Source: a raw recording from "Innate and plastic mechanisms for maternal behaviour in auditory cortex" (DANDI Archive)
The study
The authors imaged calcium in excitatory or inhibitory neurons of the auditory cortex of female mice while playing pure tones, pup distress calls, and calls morphed to be faster or slower. It asks how much of the cortex's sensitivity to pup calls is innate, and how experience with pups and oxytocin shape it.

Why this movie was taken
It belongs to the set from inhibitory neurons of pup-experienced virgins. Mouse EV104 (C57BL/6), a virgin female co-housed with a mother and litter, was imaged in vivo by two-photon microscopy in left auditory cortex. Prototypical calls (most common interval between syllables) and non-prototypical calls were played; the session name lists j1a (non-prototype), j6a and j6b (prototypes). Sound times are not stored. One grey panel shows a calcium indicator (type not recorded); a cell brightens as calcium rises with firing. The clip is an excerpt, raw frames 589-822 of 1220, 0 to 58.11 s, about 0.26 s per frame. A running mean of 7 frames (1.8 s) and 1.3 px smoothing blur fast changes. Flickering grain is photon noise, about as strong as the displayed contrast. Contrast is fixed; motion and bleaching are uncorrected. Scale is not recorded; the picture may be rotated or mirrored.

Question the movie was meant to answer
Do inhibitory neurons in this field change in brightness while prototypical and non-prototypical pup calls are played, and if so, which cells and when?

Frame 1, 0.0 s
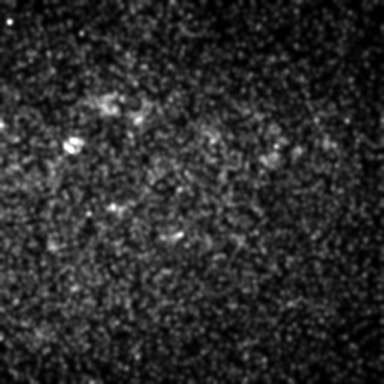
Inhibitory interneurons of the auditory cortex, a sparse minority among excitatory cells, release GABA and so set how strongly and how precisely in time their neighbours respond to sound. When such a cell spikes, voltage-gated channels admit calcium, the indicator binds it and brightens, and pumps and buffers then clear it over roughly a second or less to several seconds. The recording asks whether these cells in a pup-experienced virgin respond to pup calls, and whether syllable timing matters. In other work, maternal experience and oxytocin rebalance excitation and inhibition for such calls in left auditory cortex [PMC13321355]; this field alone cannot show that change.

At the start, the population looks mostly quiet or dim. One compact cell, probably a soma, stands out, with two bright lobes split by a darker band, perhaps because its nucleus holds less indicator. Nearby lie two hazier patches, and nearer the middle two short bright marks that could be somata or processes. A fainter group sits on the other side of the field. The low haze between them is probably neuropil and out-of-focus fluorescence mixed with photon noise, which is strong enough to carve lobes, gaps and streaks into any of these outlines. One frame cannot separate firing from high indicator expression, so these levels serve only as a baseline.

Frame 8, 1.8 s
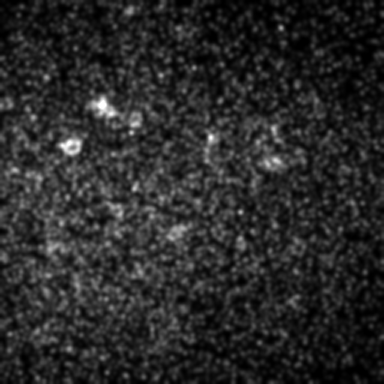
The larger hazy neighbour gives the first sign of possible activity. Its signal climbs over the first second and by about 1.5 s stands roughly half again as far above its surround, as a short burst of spikes could make it. A patch in the group across the field brightens over the same time, so the two might share an input. Photon noise is a real rival, because it makes excursions this large now and then in cell-free tissue, and averaging hides the true onset.

The other interneurons stay near their starting levels and the haze between cells falls slightly, so nothing looks like a population response to a call. The compact soma keeps its brightness while its two lobes become a ring around a dark centre. A ring would fit an indicator excluded from the nucleus, as is common with genetically encoded indicators, but noise can change the outline this much. The smaller neighbour also looks faintly ringed and is probably another soma. One of the short marks near the middle is now a broader patch, more like a soma than a dendrite.

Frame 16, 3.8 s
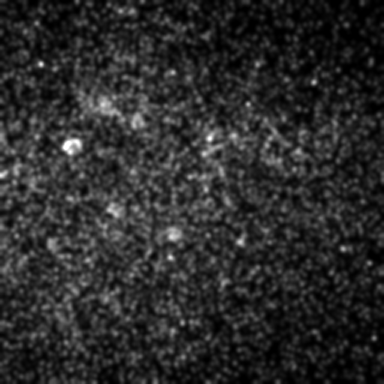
The tissue between the interneurons brightens as a whole for about two seconds, which is the main event here. The haze begins to rise near 2 s, peaks around 2.8 s at roughly a tenth above its earlier level and is still high at 3.8 s. Averaging stretches everything to 1.8 s, so the underlying event probably lasted about half a second to one second. Pooled calcium in many fine interneuron processes could do this; in striatal cholinergic interneurons the neuropil signal reports collective spiking [PMC6338468]. The rise is uneven, strong across the middle of the field and weak along part of its edge, so uniform stray light fits poorly, but a brief brain movement remains possible.

The smaller hazy neighbour brightens with the haze and peaks with it at 2.8 s, more than the haze alone would add. The larger neighbour instead falls from its earlier peak to near its usual level by 3.8 s, as calcium clearance would look, and the patch across the field dims too. The compact soma stays within noise. The event is therefore shared by the neuropil rather than by every soma, and with call times unknown it cannot be tied to a sound.

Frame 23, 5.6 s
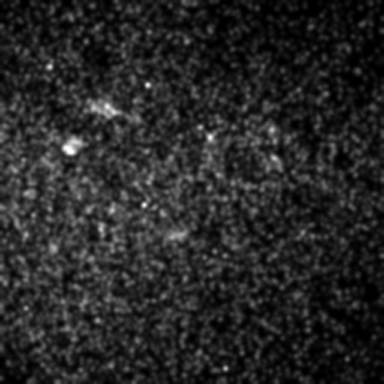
The raised neuropil haze collapses between about 3.8 and 4.6 s, so the field-wide event is over. Its fall is about as steep as averaging allows, which means the real fall was fast for calcium clearance in many processes, and this keeps a brief movement in play.

The smaller hazy neighbour fades with it and goes further. By about 5 s it has sunk almost to the level of its surround, where it stays to 5.6 s. Clearance of calcium after its peak at 2.8 s could lower it this way, as could the soma leaving the optical section.

The other interneurons do not support a shift of the whole section. The compact soma, the larger neighbour and the cells near the middle change outline, with the compact ring filling in and the larger neighbour looking like a spindle with a thin tail. Their total signals stay within photon noise, however, and noise alone can redraw shapes this much. The smaller neighbour's dimming is thus a local change in one cell, and no call response can be assigned.

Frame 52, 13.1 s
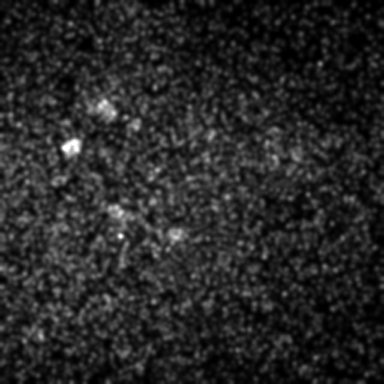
The smaller hazy neighbour shows a strong candidate calcium rise here. It is almost lost until about 6 s, climbs steeply to a bright compact spot by 7.5-8 s, then declines over the next one to two seconds. A second, weaker rise peaks near 11.5 s and the cell is dim again at 13.1 s. The climb takes about as long as the averaging window, so the true onset could be abrupt, as after a burst of spikes. A swing this large within about two to three seconds is rare in cell-free tissue, so photon noise is an unlikely full explanation.

A return of the optical section to this soma could also brighten it, but the compact soma and the larger neighbour show no matching change in total signal, which makes a shift of the whole section less likely. The two somata near the middle brighten modestly around 7-8 s and the larger neighbour dips near 9.7 s and recovers by 12.3 s; these changes are within noise. Shared firing of several interneurons is therefore not shown, and nothing can be assigned to a call.

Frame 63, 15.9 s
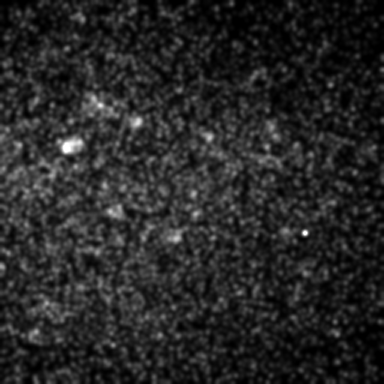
The interneurons show no rise beyond noise in this interval, so the field reads as quiet. The smaller hazy neighbour recovers from dim at 13.1 s to a compact spot by 15.9 s, but only to slightly above its average level. A few spikes could do this, and averaging would spread their onset over 1.8 s, yet photon noise makes changes of this size often.

The larger neighbour dims over the same seconds and spreads into a diffuse patch, and the patch in the group across the field is also low. Slow calcium clearance, a small focal change or noise could each produce this; the frames do not separate them. The compact soma keeps its total signal while it again looks two-lobed and then lopsided, and the two somata near the middle persist. With no cell rising clearly and no haze rising between them, the population shows no shared response. The pinpoint flashes last about as long as the averaging window and are probably single-frame noise, not spikes.

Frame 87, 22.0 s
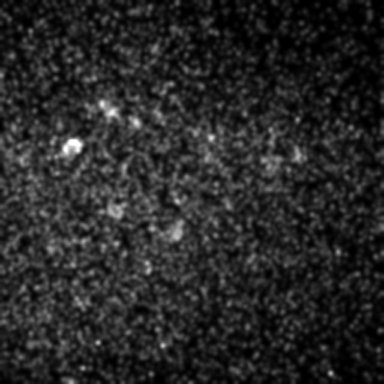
The nearer of the two middle somata has the largest rise in this interval. It is weak near 18.9 s, then becomes a small rounded body and peaks at 20.7 s, about one and a half times as far above its surround as usual, before easing by 22.0 s. A brief burst of spikes would look like this after averaging, but cell-free patches reach the same size by photon noise about half the time over a recording of this length, so the cell is only a weak candidate.

The smaller hazy neighbour looks like a compact spot, a diffuse patch and a spot again, but its total signal hardly changes, so these shapes do not report firing. The larger neighbour regains its usual level after its low at 15.9 s. The compact soma stays bright; its passage from two lobes to a solid spot and a ring, and a short tail at 21.0 s, are no more than noise can draw on a steady cell. The tail could still be a proximal dendrite. The interneurons show no shared rise and no call response can be assigned.

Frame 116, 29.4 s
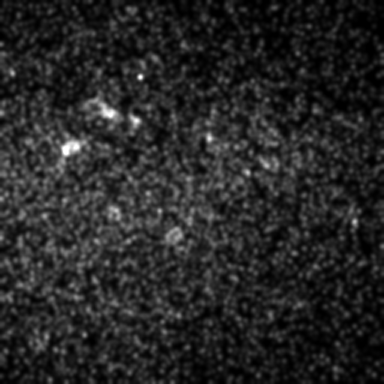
The tissue between the interneurons brightens again, and no soma clearly follows it. The haze rises from about 23.3 s, peaks near 24.6 s at some 7% above its usual level and is gone by about 26 s. It is strongest in the middle of the field and weak elsewhere, so uniform stray light fits poorly. Calcium in many fine processes firing together for about a second could produce it, as could a brief tissue movement; the frames cannot choose between them.

The two hazy neighbours do not form a convincing pair. The smaller one is low around 24 s, partly recovers, is lowest at 28.2 s and is back at its usual level by 29.4 s, while the total signal of the larger stays within noise throughout even as its outline gains a core and a slanting extension. The middle somata also fluctuate within noise; the nearer thins to a partial outline and the farther shows a dim ring at 29.4 s. The compact soma stays bright. Shared input to a few somata is therefore not supported, and no call response can be assigned.

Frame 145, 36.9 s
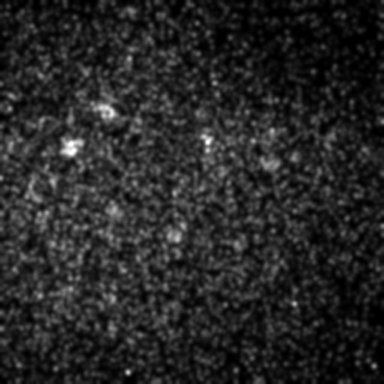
The smaller hazy neighbour shows its clearest isolated rise. It brightens from about 29.4 s, is at its highest from 30 to 31.2 s, standing nearly twice as far above its surround as usual, and is back down by about 32.3 s. A brief burst of spikes with prompt calcium clearance would look like this after averaging. No other soma rises with it, the haze between cells stays near its usual level and the compact soma is steady, so a shift of the whole optical section is a poorer fit than firing of this one cell, though a local movement cannot be excluded. The cell then stays dim, almost merging with the neuropil by 36.9 s.

The larger neighbour stays visible throughout and shows a dark centre at 36.9 s, which could be its nucleus or noise. The compact soma passes through lobed, solid, ringed and irregular outlines and dips slightly near 34.6 s, all within noise. The middle soma nearest it varies just as weakly. On the near side of the group across the field a small spot is sharp at 35.6 s, possibly local calcium or a process. No shared response appears.

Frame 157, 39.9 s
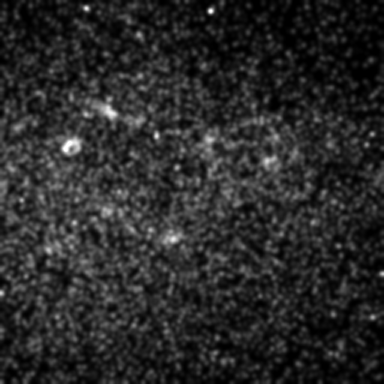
The interneurons hold steady in this interval, with no soma rising beyond noise. The smaller hazy neighbour stays dim at first and returns only to its usual level by 39.7 s, so there is no new sign of firing in it. A patch in the group across the field is the brightest change, climbing to its highest level of the interval near 39.7 s; a small calcium rise is possible, but noise is not excluded.

The haze between the cells starts to lift from about 39.2 s and is still rising at 39.9 s. Calcium in many fine processes or a brief movement could begin this way.

The compact soma turns from an irregular patch into a crisp ring by 39.4-39.9 s without a clear change in total signal. Its nucleus holding less indicator would explain the dark centre, but photon noise redraws this cell as strongly. The larger neighbour's slanting streak at 39.4 s is equally uncertain as a dendrite. The nearer middle soma is faint and the farther one clearer, both within noise. No call response can be assigned.

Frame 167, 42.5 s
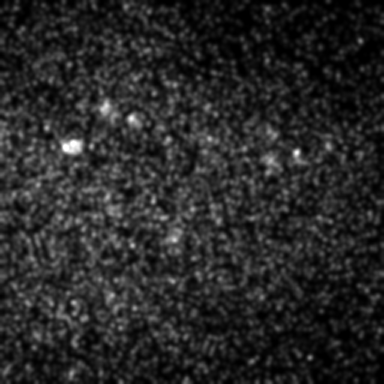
A cell deep in the group across the field shows the largest single rise of any soma-sized spot so far. It begins to climb near 41 s, peaks at about 42.2 s at more than twice its usual height above the surround, and is still sharp at 42.5 s. A burst of spikes could produce it, though photon noise occasionally makes a spot this bright. It is a different structure from the small spot on the near side of the group, which is bright from 40.4 to 41.5 s and fades by 42.5 s, so the two brighten one after the other rather than together.

The haze between the cells peaks near 40.7 s at about 6% above its usual level and subsides by about 42 s. Its rise precedes the deep cell's peak, so collective activity followed by one cell's burst is possible, as is brief movement.

The smaller hazy neighbour condenses into a compact body by 42.5 s but gains little total signal. The compact soma loses its dark centre, and the larger neighbour and both middle somata soften, all within noise. No rise can be assigned to a call.

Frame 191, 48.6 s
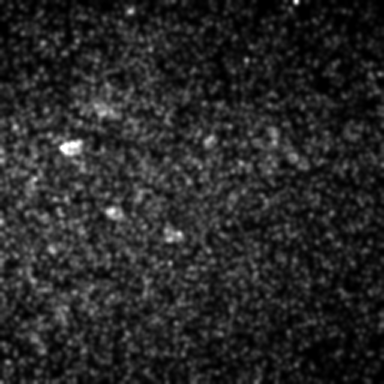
The deep cell in the group across the field loses its calcium-like signal quickly, falling back by about 43.5 s. Its whole rise and fall lasts little longer than the averaging window, so the underlying event was probably brief, either a short burst or a noise excursion. The separate spot on the near side of the group is low at 42.5 s, brightest near 44.8 s and low again by 47 s, so the two do not act as a pair.

The smaller hazy neighbour fades after about 46 s and by 48.4-48.6 s is nearly lost in the neuropil, its lowest level in this interval. A fall in resting calcium, reduced firing or a soma slipping out of the section could each do this.

The two middle somata look compact and bright at 48.6 s, but they did not dim together: the nearer is weakest at 43.0 s and the farther at 46.3 s, and both changes lie within noise. Shared input to them is therefore not shown. The compact soma stays bright as its outline changes. The population shows no shared call response.

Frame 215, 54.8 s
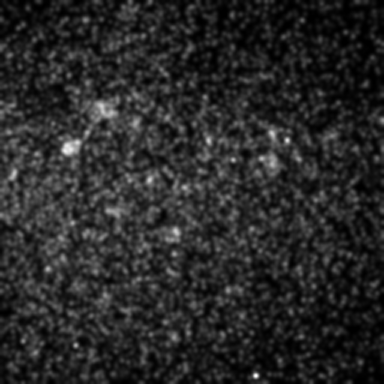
The compact soma shows a thin process, possibly a proximal dendrite. It emerges near 53.5 s and by 54.8 s reaches toward the larger neighbour. The line is brighter than noise usually draws along a path of that length, so it may be a real neurite entering the section or filling with calcium. It may pass above or below the larger neighbour, so this does not show a contact. The soma is at its brightest near 52.5 s and lower at 54.3 s, but both values lie within noise, so the process cannot be tied to calcium leaving the soma or to the section sliding off it.

The smaller hazy neighbour recovers from nearly lost at 48.6 s to its usual level by about 53 s, then softens, without a distinct peak. The small spot on the near side of the group across the field is clear from 50.7 to 53.0 s and fades by 54.3 s. The middle pair and the larger neighbour fluctuate within noise, and the haze between cells lifts by only about 3% around 53.5 s. These changes are too weak and scattered to make a shared response, and no call response can be assigned.

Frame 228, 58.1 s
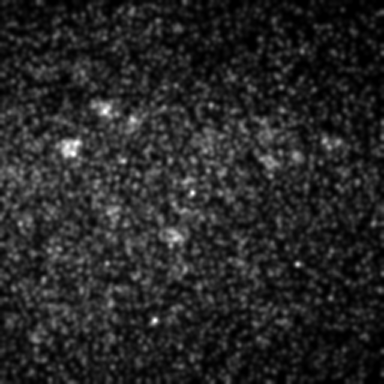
The compact soma's possible dendrite fades while the cell body persists. The process weakens from about 55 s, is little more than a stub beside the soma around 56 s and has returned to background by about 57 s. Calcium clearing from a thin neurite, the neurite leaving the section or noise could each end it. The soma itself brightens to 55.6 s, dips near 57.3 s and recovers by 58.1 s, all within noise, so it does not show a calcium rise or a section returning to it.

The smaller hazy neighbour looks condensed at 56.3-57.1 s, but its total signal only climbs gently to its usual level and does not fall afterward, so it shows no burst here. The larger neighbour shrinks to a small core and is slightly low near 56.8 s. The farther middle soma grows clearer from 57.1 s as the nearer one fades, again within noise. The haze between cells, slightly raised until about 56 s, settles by 57.5 s. The clip ends with no shared somatic rise and no call response that can be assigned.

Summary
Inhibitory interneurons release GABA to control the strength and timing of their neighbours' sound responses. Spiking admits calcium, which brightens the indicator until the calcium is cleared. Here a few interneuron somata stand out from dim neuropil, and most of them are steady within photon noise. The compact soma, the larger neighbour and the two middle somata vary no more in total signal over the clip than cell-free tissue does, and the compact soma's ring, lobed and solid forms are what noise draws on an unchanging cell, so they show neither firing nor focal movement. The tissue drifts sideways only slowly, by about a tenth of a soma's width. The smaller hazy neighbour is the exception: it varies more than any cell-free patch, with peaks near 2.8, 7.7, 11.5 and 30.5 s and lows near 5-6, 28, 36 and 48.5 s. A deep cell in the group across the field peaks at 42.2 s. The haze between cells rises briefly near 2.8, 24.6 and 40.7 s, and weakly near 53.5 s. A possible dendrite of the compact soma appears at 53.5-54.8 s and is gone by about 57 s.

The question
The movie does not answer the question. Sound times are missing, so no change can be linked to a call and prototypical and non-prototypical calls cannot be separated. The smaller hazy neighbour is the best candidate for firing, most clearly at 6-9 s and 30-31.2 s, because its neighbours stay steady; a local change of focus is not excluded. Weaker candidates are the larger neighbour at 1.5 s and the deep cell at 42.2 s. No rise is shared by all the somata, but the neuropil haze does rise together across much of the field, most at 2.3-3.8 s. To stand out from noise, a response would need to raise a cell's signal above its surround by roughly half in the compact soma and up to double in the dimmer ones. In other work with GCaMP6 in excitatory neurons, population imaging misses most events of one or two spikes [PMC8060029], so this is not evidence that the cells ignore calls. Another recording from the same animal, with brighter signal, does show large calcium rises in several inhibitory cells.

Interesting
1. The neuropil haze rises briefly and unevenly at 2.8, 24.6 and 40.7 s. It could be collective firing in fine interneuron processes, as in striatal cholinergic interneurons, where the neuropil signal reports collective spiking [PMC6338468], or brief tissue movement. The rises are clear; the cause is a guess. In the other recording from this animal, haze rises coincide with calcium rises in somata. Aligning the haze to the sound log, with a calcium-insensitive reference channel, would test it.

2. The smaller neighbour fluctuates while the cells beside it stay steady. Independent firing, perhaps of a different interneuron subtype, is the simplest guess; a local focal change is the rival. Confidence is moderate that the change is real and low that it is sound-driven. A motion-corrected trace, repeated trials and subtype staining would test it.

3. The compact soma stands about one and a half times as far above its surround as the other main somata, and its possible dendrite reaches toward the larger neighbour at 54.8 s. High expression, high resting calcium or tonic firing could explain the brightness. Cortical interneurons can be coupled by gap junctions [PMC5511827], but no contact is shown. Confidence is low to moderate for a dendrite and low for coupling. A calcium-insensitive co-label, a structural z-stack and paired recordings would test these ideas.

